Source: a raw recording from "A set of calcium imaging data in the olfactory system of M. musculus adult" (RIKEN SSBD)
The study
In vivo two-photon GCaMP imaging at several stages of the adult mouse olfactory system, comparing activity during nasal airflow (natural breathing, artificial sniffing or continuous flow) and during odors at several dilutions.

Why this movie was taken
It is one of a series pairing guaiacol or acetophenone with periodic or continuous airflow. From file labels, this trial is acetophenone 1:100 with periodic airflow, one artificial sniff per 0.6 s. The signal is from olfactory bulb mitral/tufted cells; that these are dendrites in glomeruli is inferred. The GCaMP variant is not recorded. Both panels show the same 509 x 24 µm strip (0.66 µm per pixel, enlarged 3x). Top, gray: fluorescence, lightly smoothed. Bottom: dF/F against the mean of 47-52 s, blurred by 4 µm; black no change, red +30%, yellow +80%, white +150% or more, blue -25%, cyan -50%. Detector offset was not subtracted. The 207 frames, 0.106 s apart, each average 3 scans and cover 47.0-68.8 s of a 76 s recording. Stimulus times are not recorded; odor onset near 54 s is inferred from signals in sampled trials. There is no breathing trace and no motion or bleaching correction.

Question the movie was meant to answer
Does fluorescence along the strip change with sniffs or around the inferred odor time, and if so where, when and in which direction?

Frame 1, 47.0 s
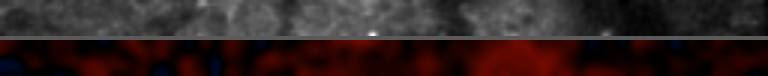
Mitral and tufted cells, the olfactory bulb's output neurons, are being filmed here through GCaMP, which brightens as calcium enters during synaptic drive and spiking. Each typically sends an apical tuft into one glomerulus, where axons of sensory neurons sharing one odorant receptor release glutamate; periglomerular and short-axon cells temper that input, and granule cells inhibit the lateral dendrites deeper down. From other work, airflow alone drives sensory axons in about half of glomeruli [PMC13116878], so sniffing can pace glomeruli without odor. The trial asks how acetophenone alters activity already paced by a sniff every 0.6 s: by adding excitation, by suppressing it, or by shifting its timing.

The bulb is now in its inferred pre-odor state. Rounded, mottled territories tens of micrometres wide, separated by dimmer gaps, fit dendritic tufts packed into neighbouring glomeruli. One territory, roughly 70 µm across, stands a little over 10% above its own 47-52 s mean almost uniformly, while the others show only weak, patchy deviations of a few percent. Remaining detector offset makes all these percentages underestimates. Such coherence suggests a shared input to one glomerulus, perhaps a sniff-driven calcium rise, but a single frame cannot separate that from spontaneous activity or slight tissue movement. Because the reference includes this period, the elevation marks a moment above average, not a departure from rest.

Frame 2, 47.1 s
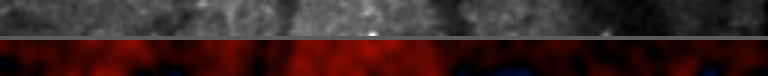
The elevated signal has moved between neighbouring territories within about 0.1 s. The glomerulus-like territory that led in the last frame has fallen from about +11% to near its own mean, while the adjacent, central one, about 100 µm wide and bounded by dim gaps, has risen to about +13% across most of its extent. A weaker, patchier rise of 7-8% appears in the tissue farther along on that side.

If this is calcium, mitral and tufted tufts in different glomeruli may be peaking at different phases of the 0.6 s sniff; in other work, sniff-locked latency varies between glomeruli and between tufted and mitral cells. Steps of about a tenth of the signal in one frame are small enough for GCaMP to follow as input rises in one glomerulus and lapses in the other. Uncorrected tissue movement, shifting each glomerulus differently through the focal plane, could also produce the swap. Recurrence every 0.6 s would favour sniff drive, though sniff-locked movement would need excluding.

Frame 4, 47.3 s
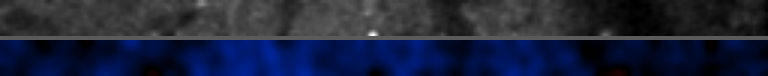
The mitral and tufted tufts have swung together from above their mean to below it, possibly the trough of a sniff-paced cycle. The territory beyond the central glomerulus's dim border dipped first, to about 5% below its mean while the central one was still about 7% up; within another 0.1 s nearly the whole strip lay below its mean, by 4-11%. Because that mean probably includes sniff-driven peaks, this need not be inhibition: calcium could simply be cleared between bouts of sensory input.

The fall is shared by several territories at once, so on its own it cannot be assigned to independent glomeruli. The central territory loses about a fifth of its fluorescence in about 0.2 s, within reach of a fast indicator such as GCaMP6f, whose half-decay can be about 0.14 s in vivo [PMC4177405]. Small bright puncta are largely spared, which argues against a simple loss of illumination but leaves tissue moving in depth possible. The staggered start of the fall keeps different sniff latencies in play; repetition every 0.6 s would support sniff locking, neural or mechanical.

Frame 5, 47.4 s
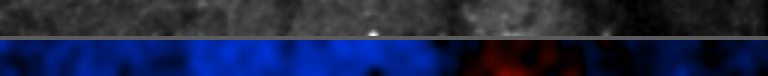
The tufts are now splitting by glomerulus. The territory beyond the central glomerulus's dim border, the first to dip, is the first to recover: within one frame it climbs from about 8% below its mean to slightly above. The central territory and its neighbour on the opposite side keep falling, to about 16-17% below. Mitral and tufted dendrites in the recovering glomerulus may be receiving the next airflow-driven glutamate input, while calcium is still clearing from the others. Glomeruli with different sensory latencies could produce such an order.

These opposite changes, divided at the dim border, argue against laser or detector drift. The bright punctum within the central territory stays in place, so a sideways shift is unlikely, but small movements in depth remain possible. The central glomerulus's fall from high to low over about 0.3 s would fit half a 0.6 s sniff, though one swing cannot establish a rhythm.

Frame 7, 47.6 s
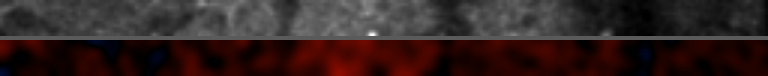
The mitral and tufted tufts are entering another high phase, and the same glomerulus leads. The territory beyond the central glomerulus's dim border climbs to about 12% above its mean while the central one is still about 5% below. Roughly 0.1 s later the central territory reaches about +10% as its leading neighbour eases to about +5%. The opposite neighbour recovers too, but so far only to slightly above its mean.

The leader also dipped first, so a repeatable lag of one to two frames now looks more likely than a chance swap. The central glomerulus was last high near 47.1-47.2 s, so its return after roughly 0.5 s is compatible with the 0.6 s sniff at this sampling. Sensory axons responding to airflow at different latencies could drive this sequence before odor. One return is not yet a rhythm, and sniff-locked movement in depth remains possible, although the bright punctum stays in place.

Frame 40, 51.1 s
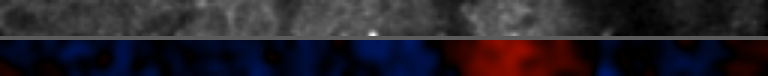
The mitral and tufted tufts are still cycling around an unchanged pre-odor state, and each cycle since 47.6 s repeats the last at the 0.6 s sniff period. The glomerulus beyond the central one's dim border is up about 10% around 50.5-50.6 s, falls about 7% below its mean by 50.8 s, and is at +12% again by 51.1 s. The central glomerulus and its opposite neighbour crest together near 50.7 s and bottom out near 51.0 s, about 16% below their means. The same glomerulus therefore still leads, by about 0.14 s, with swings much like those at 47 s.

A stable order between glomeruli fits airflow-sensitive sensory axons delivering glutamate at different latencies, with calcium cleared between sniffs. Companion trials with continuous airflow support this: there the 0.6 s component in the central glomerulus is below 1%, against about 14% here, so the pulsed air is needed for the rhythm. Sniff-locked movement would also vanish without pulses, but the tissue barely shifts sideways and neighbouring tufts cycle out of step, so it is unlikely to be the main cause.

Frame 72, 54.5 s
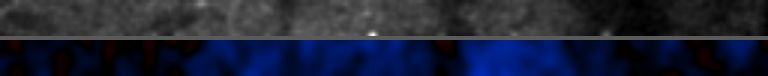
The mitral and tufted tufts are still following the sniff rhythm, with no clear acetophenone response half a second after the inferred odor onset. The leading glomerulus sits about 10% below its mean at 53.9 s, rises to about +12% by 54.1 s, and is back near -12% at 54.5 s, one cycle of about 0.6 s. The central glomerulus and its opposite neighbour bottom out at 54.0 s and crest near 54.3 s, so the lag of one to two frames persists. The stretch beyond that opposite neighbour is still near its mean at 54.5 s while the central tufts are already about 8% below theirs, but across cycles it keeps time with them.

The present low is therefore probably the ordinary trough between airflow-driven inputs, not odor-evoked inhibition. Odor may not yet have reached the epithelium, the onset estimate may be early, or these receptors may respond weakly to acetophenone. Sniff-locked movement in depth could add a little to these swings.

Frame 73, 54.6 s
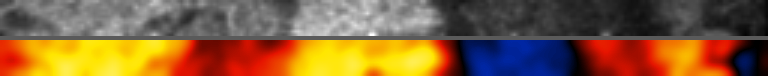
Acetophenone has probably now reached the epithelium, and the mitral and tufted tufts answer glomerulus by glomerulus. Within one frame the central glomerulus climbs from about 8% below its mean to about 80% above, more than four times its earlier sniff crests, and the stretch beyond its opposite neighbour also reaches nearly +80%. That neighbour rises only to about +25%, while tissue past the usual leader gains 20-60%. Sensory axons carrying acetophenone-sensitive receptors are probably releasing a strong burst of glutamate, opening calcium entry through synaptic receptors and spiking.

The usual leader stays about 13% below its mean, so the order has reversed: the central tufts and the far stretch rise first, ahead of their expected crest. The leader's low could still be its sniff trough, or the start of odor-driven suppression; its next expected crest will test this. Sharp borders between opposite changes, with the bright punctum in place, make movement an unlikely main cause. The odor timing was itself inferred from signals like this, so it adds no independent proof.

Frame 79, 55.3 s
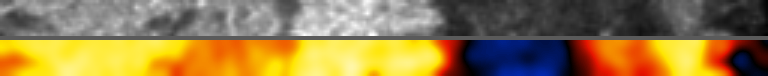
Acetophenone is now driving the tufts in bursts about 0.6 s apart while suppressing one glomerulus. The central glomerulus, its opposite neighbour and the stretch beyond crest together near 54.7-54.8 s, at about +120%, +130% and +145-150%. They fall to about +25-45% by 55.2 s, then surge again, the central one reaching about +100% in a single frame, roughly 0.6 s after its first jump. Each burst probably reflects renewed glutamate release from odor-activated sensory axons, and calcium does not return to its pre-odor mean between bursts. In companion trials with continuous airflow, odor bursts recur at the same interval, so the odor itself is probably delivered in pulses and the bursts need not be paced by the sniff. The central glomerulus again rises ahead of its opposite neighbour, so latency still differs between glomeruli.

The former leader misses the crest expected near 54.7 s, staying 7-17% below its mean and dipping deepest as its neighbours peak. That makes this suppression rather than a sniff trough. Periglomerular or short-axon cell inhibition is plausible, but so is reduced sensory input: in other work, suppressed mitral and tufted calcium nearly always came with reduced glutamate release onto the same tufts [PMC8059884]. Stable dark gaps and puncta make movement an unlikely cause.

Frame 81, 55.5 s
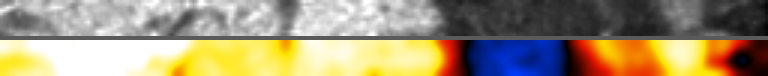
The second acetophenone burst is redistributing the response rather than enlarging it everywhere. The central glomerulus crests higher than before, about +138% against +122%, at 55.4 s and is already easing at 55.5 s. The stretch beyond its opposite neighbour returns to about the same +145-150% as in the first burst. The opposite neighbour, however, reaches only about +105% against +130%, so its tufts are already responding less. In the central tufts, fresh glutamate input may build on calcium left from the previous burst, or odor concentration may still be rising; in the opposite neighbour, receptor adaptation or local inhibition could outweigh both.

The former leader moves the opposite way, from about 9% below its mean to about 16% below as its neighbours crest. This second matching dip shows suppression recurring with each burst, through periglomerular or short-axon inhibition or through an odor-driven drop in its own sensory input. Tissue just past it stays excited, so the suppression remains confined.

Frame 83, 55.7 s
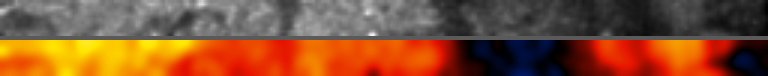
The acetophenone-driven tufts are now in the falling phase of the second burst, while the suppressed glomerulus is being released. The central glomerulus drops from about +125% to about +43% in 0.2 s, and its opposite neighbour from just over +100% to about +38%. The stretch beyond keeps about +65%, lagging slightly or holding more calcium. Glutamate input is probably pausing between bursts while dendrites clear calcium, but all three stay above their pre-odor mean. A halving within about 0.2 s suits a fast indicator such as GCaMP6f [PMC4177405].

The former leader rises meanwhile, from about 16% below its mean to only about 2% below. This mirror-image relaxation fits inhibition easing as excited neighbours quieten, or its own sensory input recovering between odor pulses. Counting 0.6 s cycles from its earlier rhythm, it should now be near a trough, so acetophenone shifts its timing as well as lowering its calcium. A similar antiphase appears in companion trials with continuous airflow, so it probably follows the odor pulses rather than a delayed airflow response.

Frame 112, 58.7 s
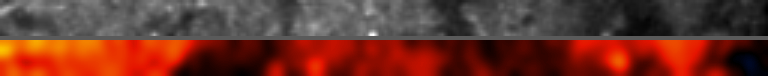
Acetophenone is still driving the excited mitral and tufted tufts in a burst every 0.6 s about 4 s after the first response, but adaptation differs between glomeruli. The central glomerulus still crests near +128% at 58.3 s, as high as in its first bursts, and the stretch beyond its opposite neighbour holds near +140%. The opposite neighbour has faded burst by burst, from about +130% to +105%, then under +85% by the fifth and about +77% now, cresting one frame after the central one. By about 58.7 s the central tufts have fallen to about +20% and the neighbour almost to its pre-odor mean, while the stretch beyond holds near +40%. Receptor adaptation, presynaptic inhibition of sensory axons or stronger local inhibition could shorten each burst and leave less calcium to carry over.

The former leader is steadily escaping suppression. Its dips as neighbours crest shrink from about -16% to about -7%, and its highs between bursts climb from just below its mean to about +10%. The loss of input or inhibition is therefore weakening with time while staying tied to each burst. Its high near an expected trough again supports a shift in timing.

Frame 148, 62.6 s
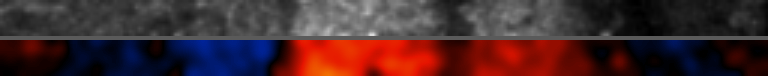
Acetophenone's excitation has ended, leaving an after-state that mirrors the odor response. The last full burst crests near 60.2 s; the next, due about 60.8 s, does not come. The central glomerulus, its opposite neighbour and the stretch beyond instead sink below their pre-odor means, to about -25%, -25% and -15% by 61.2-61.9 s. The central swing nearly vanishes for about a second, yet the former leader keeps cycling at 0.6 s, so the airflow pulses have continued and the tufts have become unresponsive. Adapted sensory axons, lingering inhibition or calcium-activated potassium currents could all do this.

The former leader does the reverse. It jumps to nearly +40% at 60.7-60.8 s, just as excitation fails, then stays 10-30% above its mean while slowly declining, as if rebounding from suppression. Such inverted after-responses, with excited glomeruli suppressed and suppressed ones excited, are known from other mouse bulb recordings [PMC13066794]. It again crests one to two frames before the central glomerulus, so its shifted timing lasted only while the odor did.

The central glomerulus is now recovering: a small crest of about +17% at 62.1 s is followed by about +32% at 62.6 s, already twice its pre-odor crests, while its opposite neighbour and the stretch beyond stay below their means. Bleaching could not explain the former leader's rise.

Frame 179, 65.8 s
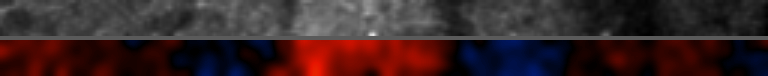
The mitral and tufted tufts are coming out of the post-odor after-state, and the central glomerulus responds to each sniff more strongly than before odor. Its crests grow over successive sniffs, from about +45% at 62.7 s to +53% and then to a plateau near +60-66% by 63.9 s; at 65.4-65.7 s it swings from about +3% to +65%, against pre-odor crests of 11-18%. The stretch beyond its opposite neighbour has passed recovery too, cresting at about +25% against under +10% before odor, whereas the opposite neighbour has only regained its pre-odor crest of 15-18%. This recovery argues against bleaching as the main cause of their undershoot and fits inhibition, adaptation or potassium currents wearing off.

The former leader has lost its sustained elevation, cycling between about -5% and +14%, which fits a transient rebound. It still crests about one frame before the central glomerulus, so the pre-odor lead holds.

The enlarged central response could reflect sensitised sensory axons, weakened local inhibition or a trace of odorant left in the nose. It recurs in a second acetophenone trial and in a guaiacol trial, which makes slow focus drift unlikely, and no such rhythm appears with continuous airflow, so it depends on pulsed air.

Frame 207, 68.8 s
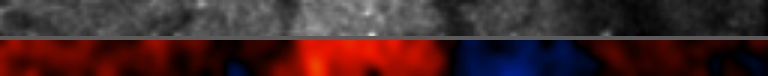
The central glomerulus still responds strongly to each sniff 3 s later, so its enlarged post-odor response is sustained over every cycle in between. Its mitral and tufted tufts climb from about -3% at 68.4 s to +64% at 68.6 s, then fall to about +25% by 68.8 s. Both trough and swing exceed their pre-odor values, suggesting stronger airflow-driven input or weaker inhibition within this glomerulus, on top of slightly higher calcium.

The gain is not confined to it. The stretch beyond its opposite neighbour crests at about +23-26%, over twice its pre-odor size, and tissue past the former leader at about +17% against 5%, while the opposite neighbour is unchanged at about +10-18%. All the enlarged sites had held strong bursts throughout odor, so past excitation or a trace of odorant in the mucus could have raised their sensitivity to airflow; the movie cannot separate these.

The former leader still crests first, at 68.5 s, followed by the central tufts at 68.6 s and lastly the opposite neighbour at 68.7 s. Its lead has therefore returned, with swings of about -6 to +10% that are only slightly smaller than before odor, so there is no strong sign of extra lateral inhibition from its neighbour.

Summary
Mitral and tufted cell tufts collect glutamate from sensory axons in each glomerulus, while local interneurons shape that input. From 47 to 54.5 s, several glomeruli cycled by about ±10-17% at the 0.6 s sniff period, with the glomerulus beside the central one cresting about 0.14 s before it. At about 54.6 s acetophenone probably arrived. The central glomerulus and the stretch beyond its opposite neighbour rose to about +80% in one frame, while the former leader stayed about 13% below its mean and missed its next crest. Excited tufts then gave ten bursts, 0.6 s apart, most without clearing their calcium, until about 60.5 s. The opposite neighbour faded from the second burst on, and the former leader gradually escaped suppression. When odor ended, the pattern inverted: by 61.2-61.9 s the excited glomeruli lay 15-25% below their means and the central one barely cycled, while the former leader jumped to nearly +40% and then declined. The central glomerulus recovered within about 2 s to sniff responses of about +65%, sustained through 68.8 s.

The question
The movie answers this well for what changed, less well for why. Fluorescence clearly changes around the inferred odor time: 54.6 s shows abrupt excitation in the central glomerulus, in the stretch beyond its opposite neighbour and in tissue past the former leader, with a sharply confined decrease in the former leader. The bursts end near 60.5 s. Cycling at 0.6 s is present throughout the pre-odor period, above and below the mean. In companion trials with continuous airflow the pre-odor cycle is nearly absent (below 1% against about 14% in the central glomerulus), so pulsed airflow drives it. Odor bursts persist with continuous airflow, so the odor is probably pulsed too, and their rhythm cannot be credited to sniffing alone. Stimulus and breathing were not recorded, and the onset was inferred from similar signals. Lateral movement is negligible and neighbouring glomeruli cycle out of step, so movement is unlikely to be the main cause. A second acetophenone trial shows the same sequence.

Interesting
1. The former leader lost calcium during odor, crested between its neighbours' bursts, then rebounded at 60.7 s. Its dips also follow odor bursts under continuous airflow, so they are tied to odor rather than to airflow. Lateral inhibition is plausible, but reduced sensory input is at least as likely: elsewhere, suppressed mitral and tufted calcium nearly always accompanied reduced glutamate [PMC8059884]. I am confident of the decrease, less so of its cause. Imaging glutamate or the sensory axons alongside, or silencing short-axon cells, would separate these.

2. Airflow responses were larger after odor. The central glomerulus crested at about +65% against 11-18% before, and the far stretch and tissue past the leader more than doubled. The central gain repeats in a second acetophenone trial and a guaiacol trial and does not appear as a rhythm under continuous airflow, so focus drift is unlikely. Sensitisation, weakened inhibition or odorant held in the mucus remain possible; confidence in the change is high, in its cause low. Odor-free trials, longer recording and a photoionisation detector would test it.

3. Adaptation differed. The opposite neighbour's crests fell from about +130% to +76%, while the central glomerulus and the far stretch held theirs; the same contrast appears in the other trials examined. Receptor adaptation or presynaptic inhibition may differ. Confidence in the difference is high, in its mechanism low; repeated trials across dilutions, with GABA-B blockade, could distinguish them.

